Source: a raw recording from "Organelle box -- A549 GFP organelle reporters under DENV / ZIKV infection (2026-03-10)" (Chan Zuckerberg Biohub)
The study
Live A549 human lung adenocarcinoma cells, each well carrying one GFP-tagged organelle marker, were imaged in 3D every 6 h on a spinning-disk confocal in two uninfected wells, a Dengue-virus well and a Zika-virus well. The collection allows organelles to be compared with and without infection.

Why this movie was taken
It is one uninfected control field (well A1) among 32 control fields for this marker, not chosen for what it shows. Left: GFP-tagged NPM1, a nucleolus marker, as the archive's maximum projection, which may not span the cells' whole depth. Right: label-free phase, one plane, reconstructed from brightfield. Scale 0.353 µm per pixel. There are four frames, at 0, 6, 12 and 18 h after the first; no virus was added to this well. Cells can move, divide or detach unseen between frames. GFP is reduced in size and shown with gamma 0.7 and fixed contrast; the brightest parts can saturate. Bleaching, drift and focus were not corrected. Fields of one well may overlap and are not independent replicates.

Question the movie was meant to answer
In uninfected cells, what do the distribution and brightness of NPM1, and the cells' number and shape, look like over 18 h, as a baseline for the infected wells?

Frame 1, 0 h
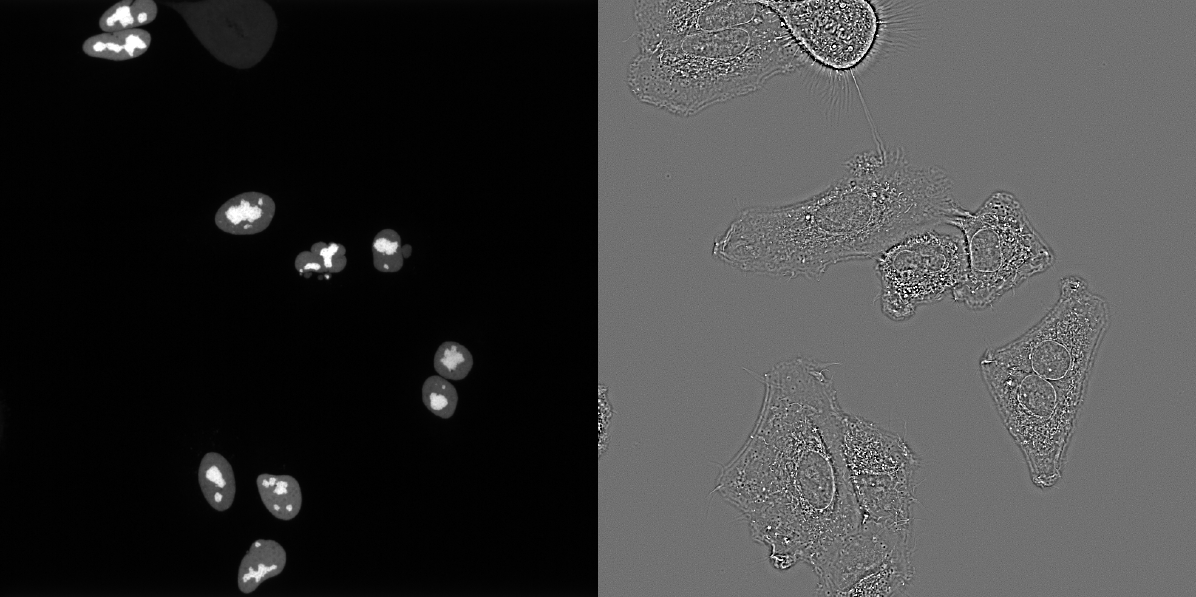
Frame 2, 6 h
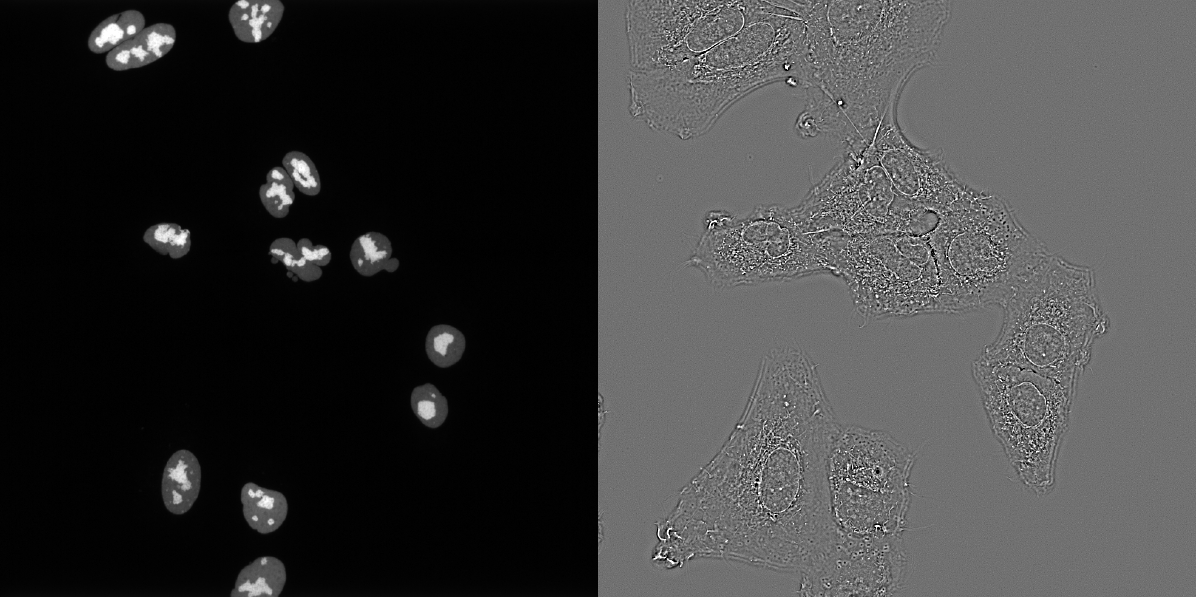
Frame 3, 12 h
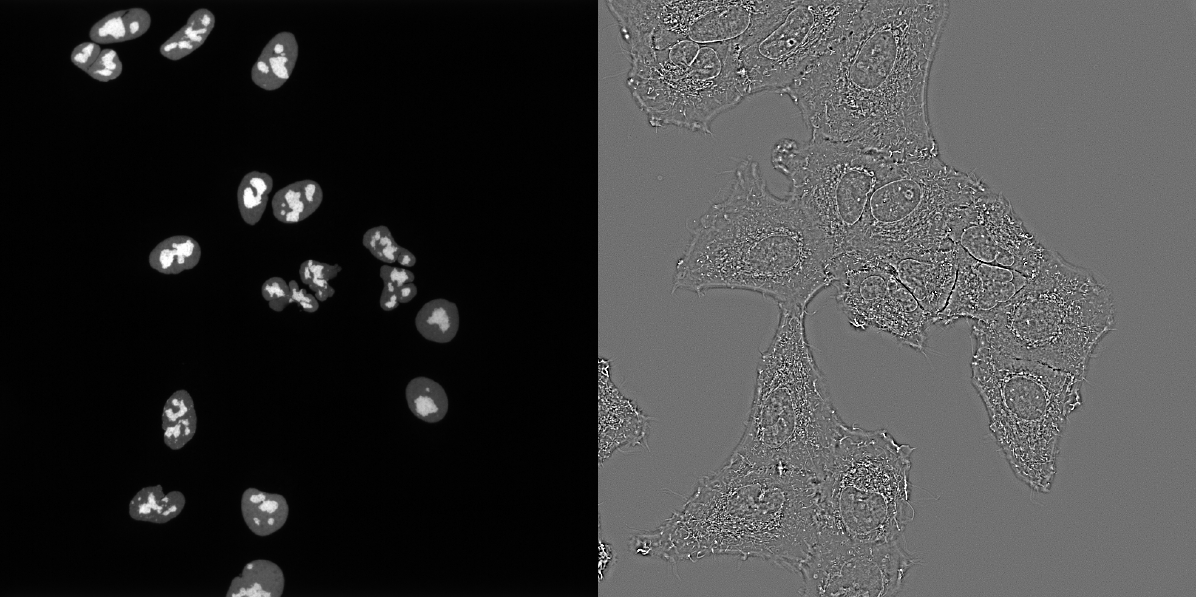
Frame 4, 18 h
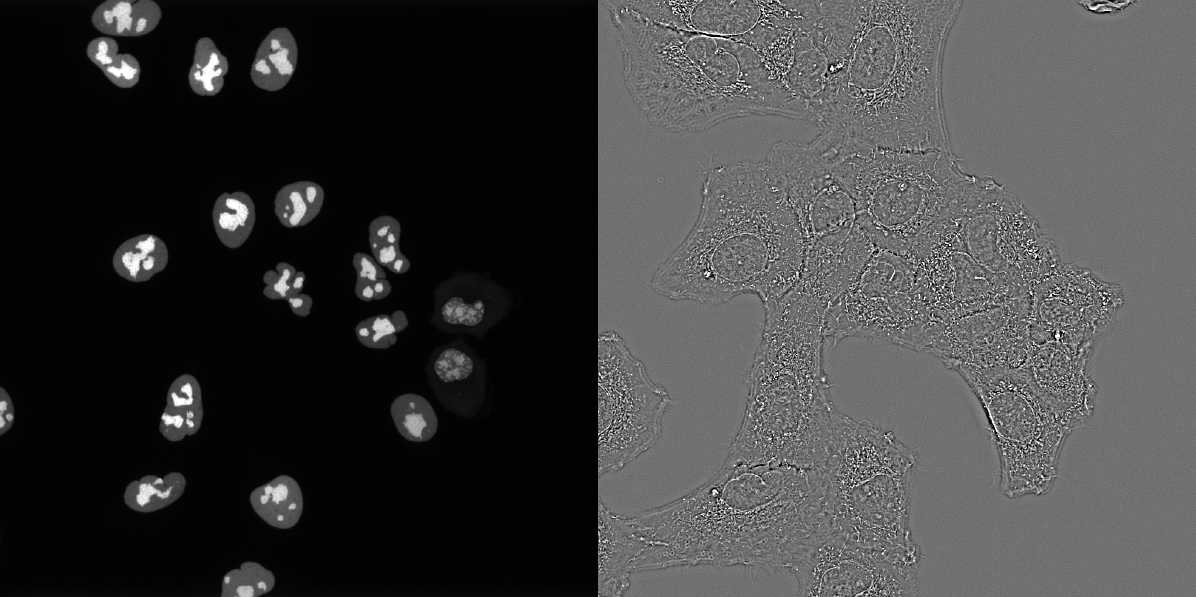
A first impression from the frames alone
A lobed, fragmented nuclear phenotype appears to be inherited and amplified from two cells to four without arrest. Frames: at 0 and 6 h only two neighbouring cells in the middle group have multilobed or satellite-bearing nuclei. At 12 h four smaller misshapen nuclei lie there in separate phase outlines, and all four persist at 18 h. No other nucleus in the field is as fragmented. Knowledge: A549 cells are generally considered p53 wild-type, and missegregation often triggers p53-dependent arrest, so two such cells dividing within one 6 h window is notable. Inference: the two cells may be sisters of a clone with a heritable defect (recurrent missegregation, dicentric chromosomes, or faulty lamina or envelope reassembly). An uninfected background of such cells could also be misread as a viral effect. The divisions themselves were not seen.

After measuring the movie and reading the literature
Two cells with misshapen nuclei become four
In an uninfected dish, two neighbouring lung cancer cells with misshapen nuclei were replaced within six hours by four such cells, most simply because both divided unseen, but one such event and no test of the cause cannot show that the defect is inherited.

The tests that inheritance needs could not be run: continuous tracking, chromosome and lamina markers, and a count over all 32 control fields. What follows rests on one event, two cells becoming four.

Two neighbouring uninfected A549 cells had abnormal nuclei at 0 and 6 h, one multilobed and one nearly round with a single bud. At 12 h four separately outlined cells lay there, 4 of 4 with irregular nuclei, and four remained at 18 h. Two unseen divisions are the simplest account (about 0.8). The totals are not fully tidy: summed GFP rose 1.22-fold on the left but 1.61-fold on the right, against 1.22 and 1.26 in ordinary divisions. Wrong pairing, an incoming cell, or flattening could explain that.

The shape difference is moderate. At first sight, 4 of 4 daughters had solidity below 0.93, against 1 of 8 in four presumed control pairs. By 18 h only 2 of 4 were still clearly below, while 6 of 6 control daughters followed for six hours were smooth. An ordinary division also lowered solidity briefly. The number of abnormal cells doubled; growing severity was not shown. The four are two related pairs, not four independent cases.

Irregular nuclei are background: 3 of 3 other control fields and 2 of 2 infected fields opened contain them. None of the three controls clearly repeats the two-to-four event. A dim cluster in the same well is ambiguous. A lobed pair in well B1 appears to round up (tracking inferred), and the most fragmented nucleus in another B1 field did not visibly divide.

Could processing produce this? A maximum projection can merge overlapping nuclei, may miss depth, and distorts summed intensity; the 6 h gaps hide mitosis and migration. Single-plane phase outlines match the GFP contours, so the lobes and the four cells are real, but quantities and pairing are less secure.

Cause is untested. Nothing reports chromosomes, lamina, p53 or p21, and the daughters were followed for at most 12 h, so neither missegregation nor escape from arrest can be judged.

The nearest paper opened, PMC2851613, already shows micronucleated HeLa cells passing on disorders that are 'typically amplified', though cells with only buds usually fared better. PMC6505630 and PMC13672370 show repeated missegregation and lasting low solidity in induced settings. PMC9968706 shows micronucleated lineages dwindling. The dataset record reports none of this. What is left is one unconfirmed example in untreated A549, and a practical caution: in this dataset irregular nuclei should not be called a viral effect without counting this background.

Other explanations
1. Transient early-G1 irregularity, contributing (about 0.35). For: 2 of 4 daughters reached 0.931 by 18 h; a lobed pair in B1 field 15 (0.933, 0.950) was 0.951/0.934 at 6 h and appears rounder later (tracking inferred). Against: L and R were abnormal in both earlier frames; 2 of 4 are still 0.846 and 0.901; a third B1 nucleus stayed lobed (0.90-0.93).
2. Heritable defect in a clone, parents being sisters (about 0.15). For: adjacency, division in the same window, GFP at the low end of the field. Against: normal neighbours share that brightness, L and R differ by 39% in summed GFP at 0 h, and neighbours dividing in one 6 h window is not rare if cells divide about daily (inference).
3. One or more of the four came from elsewhere (about 0.15). For: right-pair GFP excess; 6 h gaps. Against: no similar lobed cell is missing from elsewhere in the field; entry from outside is not excluded.
4. Two nuclei broke up without division (about 0.03). Against: four phase outlines.
5. Projection or display artefact (about 0.02): phase outlines agree.
6. Interphase deformation or stress from plating, imaging or tagging: not testable here. A dim A1 field 7 nucleus may have become dumbbell-shaped without dividing (summed GFP 205 to 227), which would count against mitosis as the only origin.

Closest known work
Nearest, opened in passages: PMC2851613, HeLa H2B-GFP under low hydroxyurea. Micronucleated cells often divided into daughters with more micronuclei; disorders were 'delivered to descendent cells and typically amplified'. Same: abnormal cell to more abnormal cells. Differs: drug, HeLa, micronuclei, filmed mitoses. It also says cells with nuclear buds generally did not have such outcomes, which counts against the analogy for R.
PMC6505630 (opened in passages): micronucleated PtK1 cells missegregate again; 41.5% of divisions gave micronuclei in one or both daughters. Differs: STLC-induced, PtK1.
PMC9968706 (opened in passages): includes untreated micronucleated HeLa; new micronuclei form mainly in micronucleated lineages, whose proliferation falls after F1 and whose micronucleated fraction declines to almost zero by F5, against lasting inheritance.
PMC13672370 (opened in passages): low solidity over several cycles in p53-depleted RPE-1 after mitotic slippage. Differs: induced tetraploidy.
PMC13761373 (opened in passages): blebs in mouse fibroblasts, typically formed within 12 h of mitosis.
PMC6835885 (not opened, abstract): A549 has wild-type p53.
What is left as new: only an unconfirmed single example in untreated A549.

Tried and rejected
Brightness as a clone marker: overlaps normal neighbours. Automated count at solidity below 0.93: touching normal nuclei also fall below, so no rate of lobed nuclei is given. Phase correlation for drift: implausible jumps. Clustering statistics: too few fields. A1 field 7 as a repeat: dim nuclei of 0.963 and 0.981 at 12 h, then 0.81-0.96 pieces at 18 h; the first was 0.93 at 0 h and 0.95 at 6 h, one cell lies on the frame edge, and parentage is ambiguous, so it supports neither side. B1 field 1: the most fragmented nucleus did not visibly divide in four frames; GFP in its cytoplasm at 12 h suggests envelope rupture (inferred). It is 0 of 1 for fragmented cells dividing there. No paper found settles p53-dependent arrest in A549.

